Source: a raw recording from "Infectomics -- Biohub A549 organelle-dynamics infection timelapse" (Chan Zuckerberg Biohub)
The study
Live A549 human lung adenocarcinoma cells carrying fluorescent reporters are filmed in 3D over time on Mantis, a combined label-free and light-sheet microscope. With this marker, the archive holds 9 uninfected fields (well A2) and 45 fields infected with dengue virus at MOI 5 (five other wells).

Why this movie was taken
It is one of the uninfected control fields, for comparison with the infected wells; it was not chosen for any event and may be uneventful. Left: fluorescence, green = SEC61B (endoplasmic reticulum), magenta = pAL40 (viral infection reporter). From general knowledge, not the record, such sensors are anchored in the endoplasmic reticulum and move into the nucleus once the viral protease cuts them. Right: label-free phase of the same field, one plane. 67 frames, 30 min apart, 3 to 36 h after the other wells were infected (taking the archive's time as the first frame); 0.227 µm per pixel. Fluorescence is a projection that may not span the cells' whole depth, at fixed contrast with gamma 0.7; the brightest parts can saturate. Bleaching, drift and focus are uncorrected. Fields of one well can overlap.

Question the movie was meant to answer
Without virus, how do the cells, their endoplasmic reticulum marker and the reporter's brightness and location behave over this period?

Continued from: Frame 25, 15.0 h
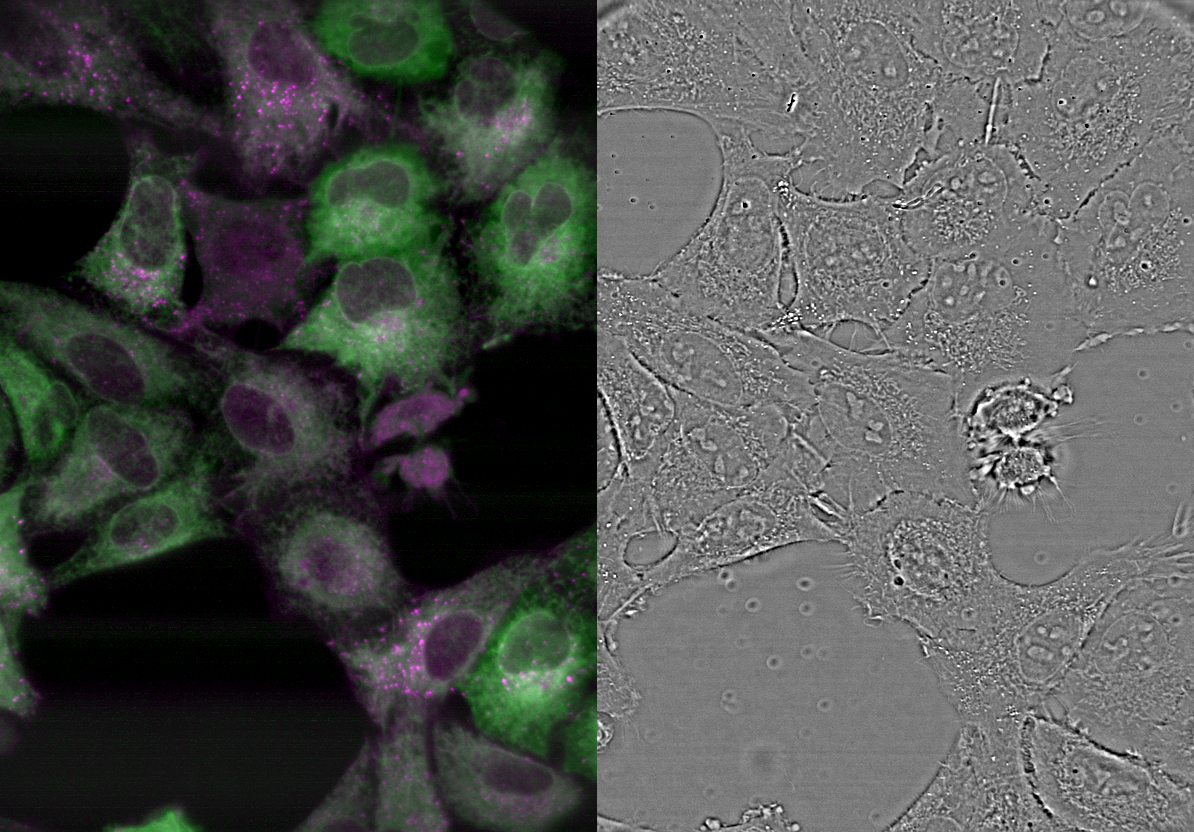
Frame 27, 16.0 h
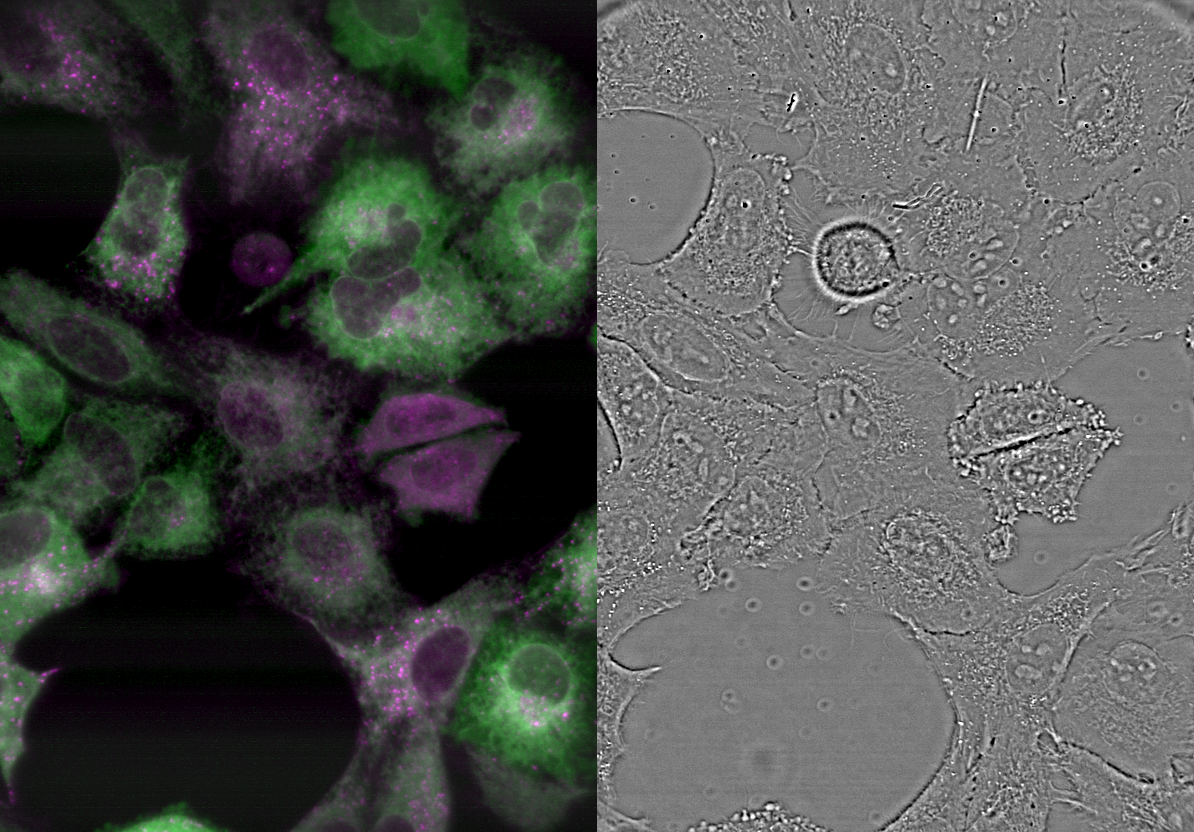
The compact cell has now clearly divided: by 15.5 h its blebbing halves have spread into two daughters with visible nuclei, which excludes fragmentation by death. Both inherit diffuse pAL40, but their re-formed nuclei are rimmed and only about 0.5-0.6 times as bright as the adjacent cytoplasm, so division released no reporter into them.

The other SEC61B-poor cell with diffuse pAL40 stays flat until 15.5 h, then is a smooth sphere ringed by retraction fibres at 16.0 h. Mitotic rounding is likely, and its nearly uniform pAL40 can reflect the thickness of a round cell seen in projection. A SEC61B-rich neighbour, the recent lower daughter, extends a thin process toward the vacated space. Its nucleus shifts to the opposite side of the dense ER and pAL40 cluster and becomes more lobed, probably through cytoskeletal forces on a pliable envelope. The straight strand toward its sister persists, compatible with a bridge.

The cell below the compact pair stays flat with its nucleus, and its pAL40 remains mainly in the cytoplasm.

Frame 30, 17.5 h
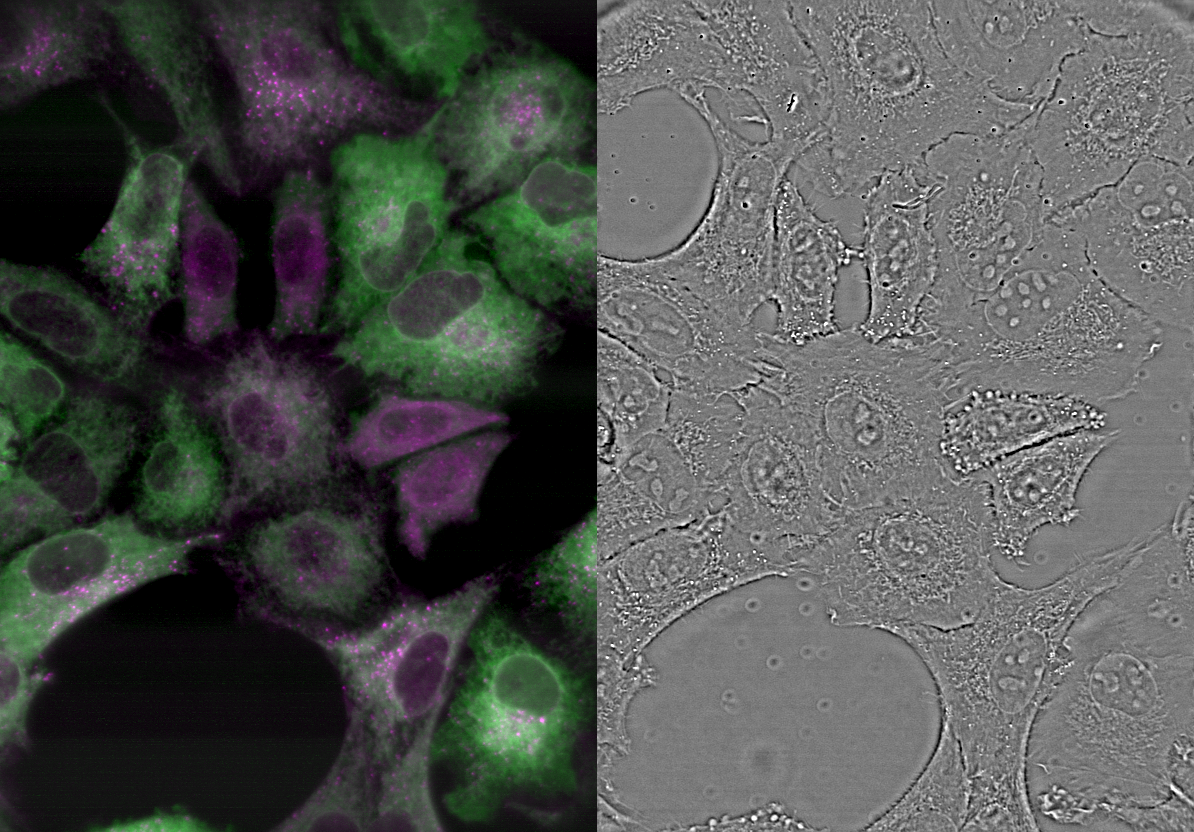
The flat, SEC61B-poor cell that had rounded by 16.0 h has completed division. By 16.5 h two daughters are spreading on either side of its former position, and by 17.0 h both have distinct nuclei. A thin, beaded strand still joins them at 17.5 h, probably an intercellular bridge. At 16.5 h pAL40 looks nearly even across the still-thick daughters, but by 17.0 h each nucleus has a pAL40 rim and a darker interior, roughly 0.3-0.9 times the cytoplasm beside it. The nuclei stand out mainly because SEC61B is absent from them. The reporter is therefore not held in nuclei after division; it re-forms the envelope and ER pattern within about half an hour.

The straight strand between the earlier SEC61B-rich sisters disappears by 17.0 h, consistent with abscission if it was their bridge. The lower sister withdraws its thin process by 16.5 h but keeps a lobed nucleus. Beside it, an older daughter's nucleus rounds out by 17.0 h, then indents again, so nuclear shape still responds as these cells spread.

The compact cell's daughters retain diffuse pAL40 as one narrows and the other extends a lobe.

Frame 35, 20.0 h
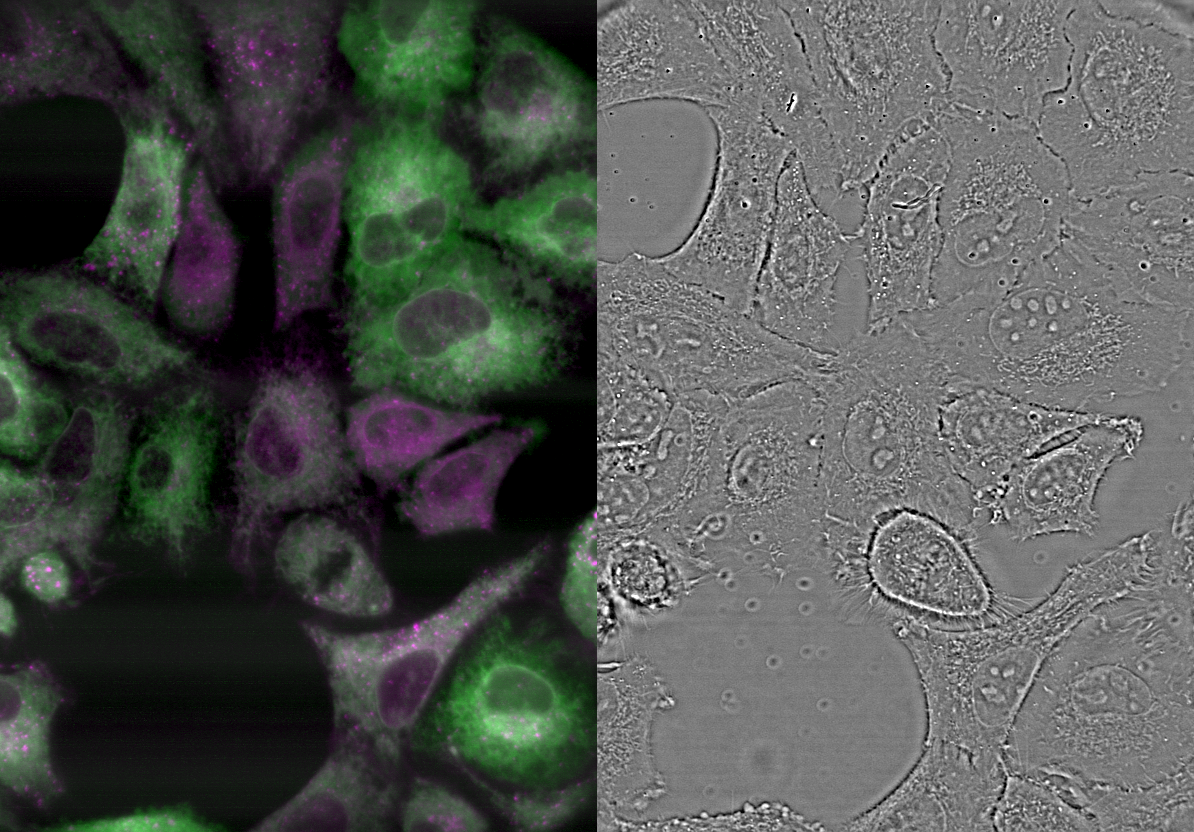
The uninfected cells keep dividing, and pAL40 follows the ER through mitosis. A cell beside the large gap goes from flat at 19.5 h to an ovoid on retraction fibres at 20.0 h. Its ER surrounds a SEC61B-poor band, probably aligned chromosomes at metaphase. pAL40 in that band is only about a fifth of the level beside it, so the reporter stays with the membranes and does not mix over the chromosomes when the nuclear barrier opens.

Across the gap, a long marginal cell with a patchy, contoured nucleus at 19.5 h pulls back, and at 20.0 h a small round body with dense pAL40 puncta lies there with another at the field edge. Nuclear remodelling before contraction makes division likely, but respreading must exclude death.

The daughters of the flat, SEC61B-poor cell keep pAL40-rimmed nuclei that are dimmer than the brightest cytoplasm from 18.0 to 20.0 h. In one, thick cytoplasm beside and over the nucleus makes the contrast weaker.

The SEC61B-rich lower sister's nucleus constricts gradually into two lobes while its surroundings stay spread, so this is deformation rather than mitosis.

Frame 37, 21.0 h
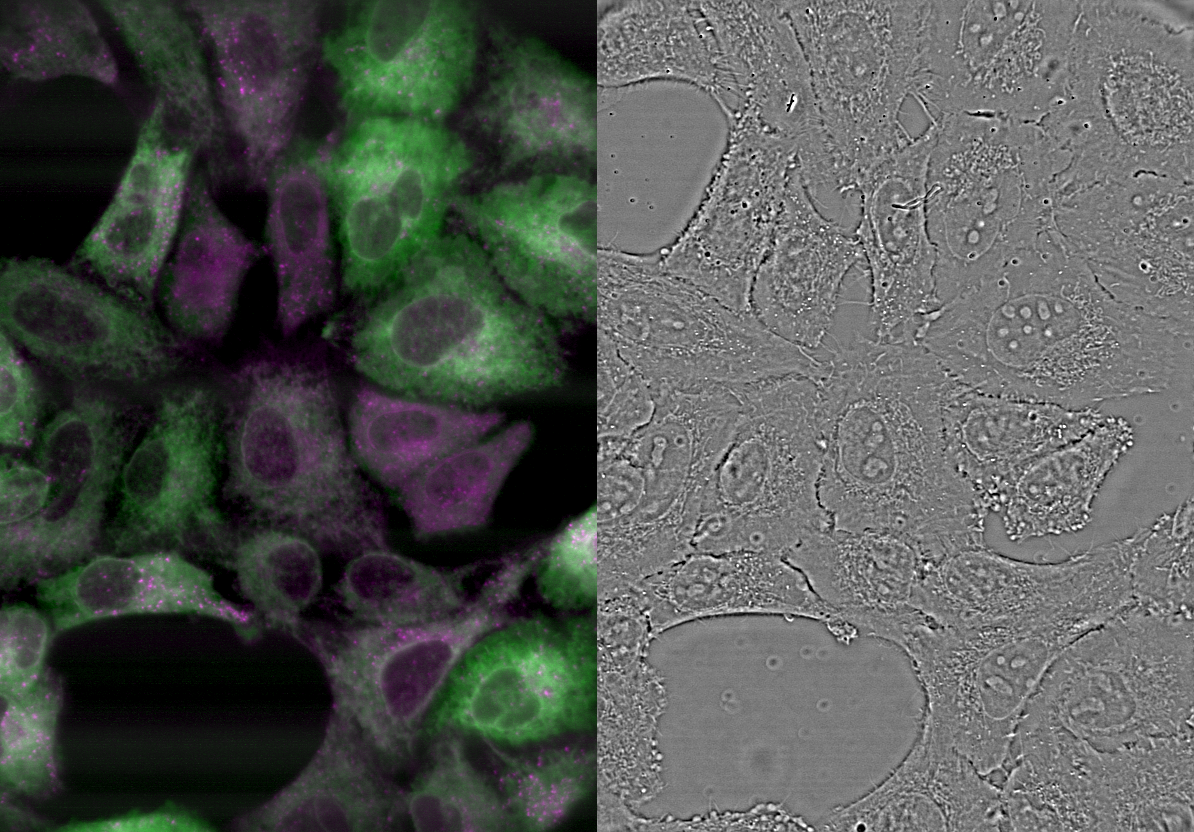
The suspected metaphase was real, and the cell left mitosis quickly. By 20.5 h two flattening daughters with ER-rimmed nuclei replace it, and by 21.0 h both are spread, so anaphase and cytokinesis fell between frames. pAL40 rims both new nuclei, and their interiors are already dimmer than the cytoplasm: about half its level in one daughter at 20.5 h and half to two-thirds in both at 21.0 h. Reporter that stayed on ER membranes through mitosis would give this pattern; any release into the nucleus must have been small or shorter than one frame.

The round body with dense puncta was probably a daughter, not a dying cell. By 20.5 h it has a clear nucleus and pushes a SEC61B-positive front along the gap's margin. By 21.0 h it nearly meets a new daughter, with pAL40 puncta reaching into its tip. The body at the field edge also respreads with a nucleus.

The SEC61B-rich cell beside the gap stays flat while its smooth nucleus becomes indented, then lobed, as the ER and pAL40 cluster moves around it. Cytoskeletal repositioning is likely, but early mitosis is possible.

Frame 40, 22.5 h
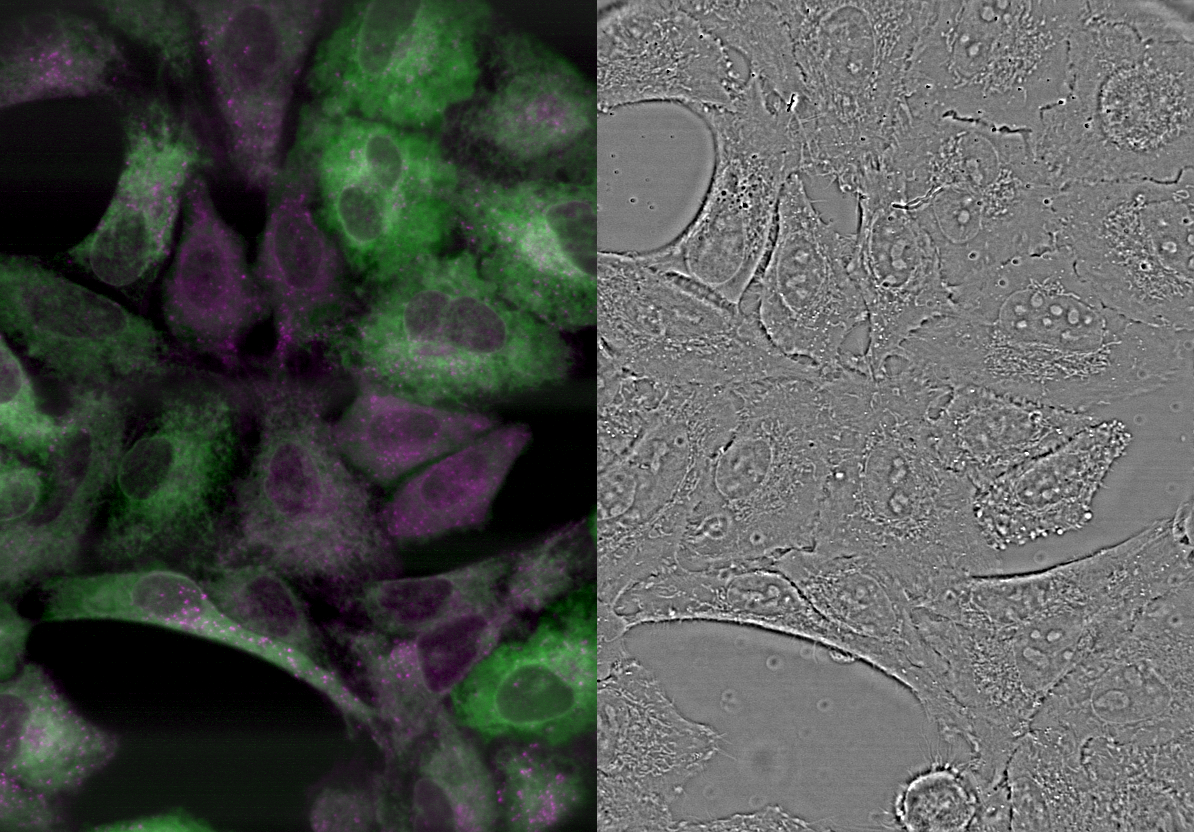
The SEC61B-rich cells' nuclei keep deforming without dividing. Beside the large gap, the lobed nucleus rounds out from 21.5 h and is a smooth oval by 22.5 h, so early mitosis is now unlikely there. Above the compact cell's daughters, a smooth nucleus indents by 21.5 h and becomes bilobed, with dense ER at the cleft. Its distinct nucleoli and spread cell body fit interphase deformation, probably by forces around the centrosome. The lower sister's two lobes also separate further.

The margin cell has stretched into a long arc along the gap, with ER and pAL40 puncta running into its extension; curved-edge tension may help align it. Opposite, another cell pushes a broad lamella into the gap. A cell at the gap's lower edge contracts into a sphere by 22.5 h, probably entering mitosis, though death is not excluded.

The flat cell's daughters reshape, one extending a transient puncta-bearing tail at 22.0 h. Without virus, no cell gains clear nuclear pAL40 enrichment.

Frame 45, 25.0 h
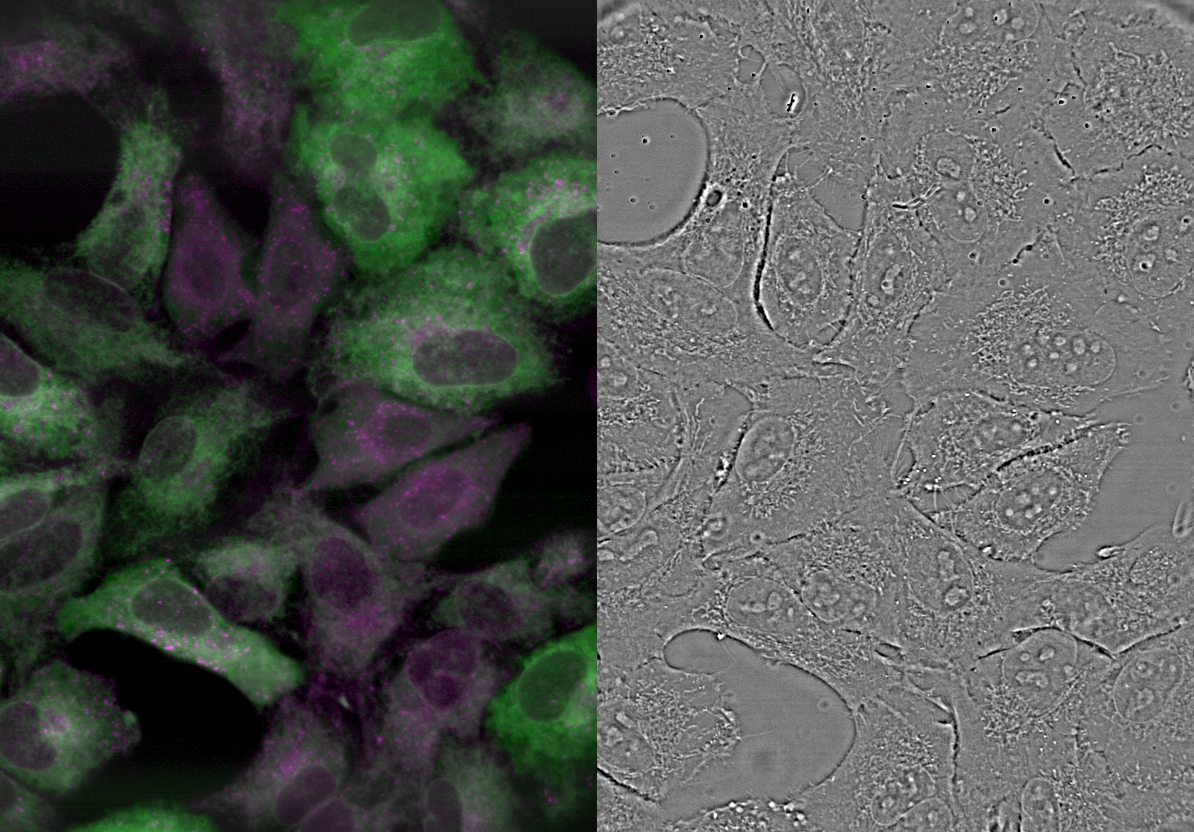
The uninfected sheet is now mostly closing its large gap and rearranging. The arc-shaped margin cell gives up its long, thin reach: it is still stretched at 23.0 h, then shortens and broadens by 24.0 h into a blunt end filled with ER and pAL40 puncta, probably through contraction and renewed protrusion. Cells across the gap advance, while the broad lamella only ruffles and fluctuates.

The sphere at the gap's lower edge did not die. By 23.0 h a spreading cell with a clear nucleus is there, and two adjacent nuclei are visible at 25.0 h, so division is likely, though the split was not seen.

Above the compact cell's daughters, the bilobed nucleus returns to one oval by 25.0 h, confirming reversible interphase deformation; the lower sister's lobes persist. The central cell crawls toward the gap, carrying its nucleus along. Its nucleus stands out for pAL40 only because SEC61B is absent there: the reporter inside is about half the level of the dense cytoplasm beside it, so cleavage is not indicated.

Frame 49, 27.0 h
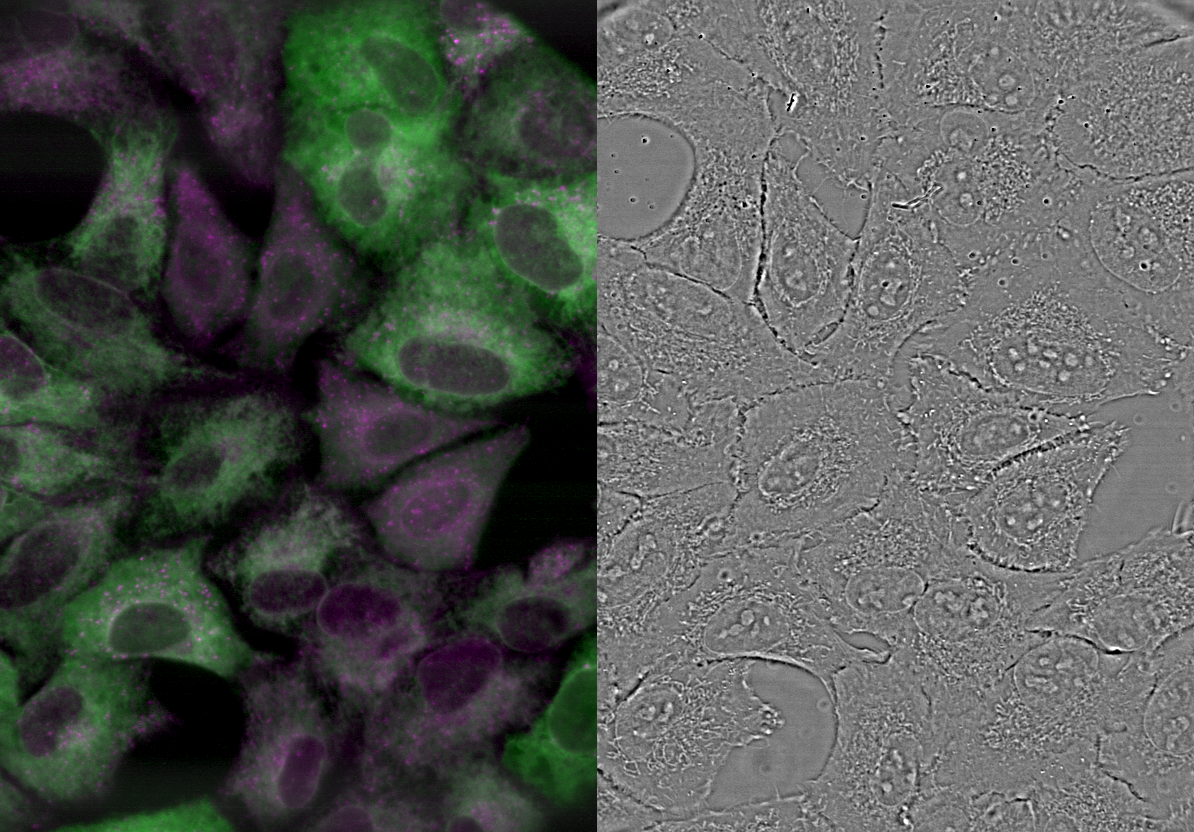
Without virus, the sheet keeps closing its gap by crawling and remodelling, with no completed division and no death visible. The SEC61B-rich margin cell gives up its elongated shape. From 25.5 h its body bulges away from the gap, and its trailing end then shortens until it is compact by 27.0 h, with the nucleus against the gap's edge and pAL40 puncta mostly on the opposite side. Cortical contraction and repolarization would explain this. The gap shrinks mainly because the cell opposite advances a ruffled front. In the upper corner a spread cell's nuclear outline breaks up by 27.0 h, perhaps entering mitosis.

Above the compact cell's daughters, the nucleus indents again at 25.5 h, with ER dense in the cleft, and is oval by 27.0 h, so it can deform and recover repeatedly within two hours. The lower sister's two lobes persist but become unequal.

The central cell and a lower neighbour have sharply outlined nuclei that contain some pAL40 but little SEC61B. In the central cell the nuclear level is only about 0.4 times the cytoplasm, so this is faint baseline rather than cleavage. A cell with bright pAL40 puncta enters at 26.0 h, adding to cell-to-cell variation.

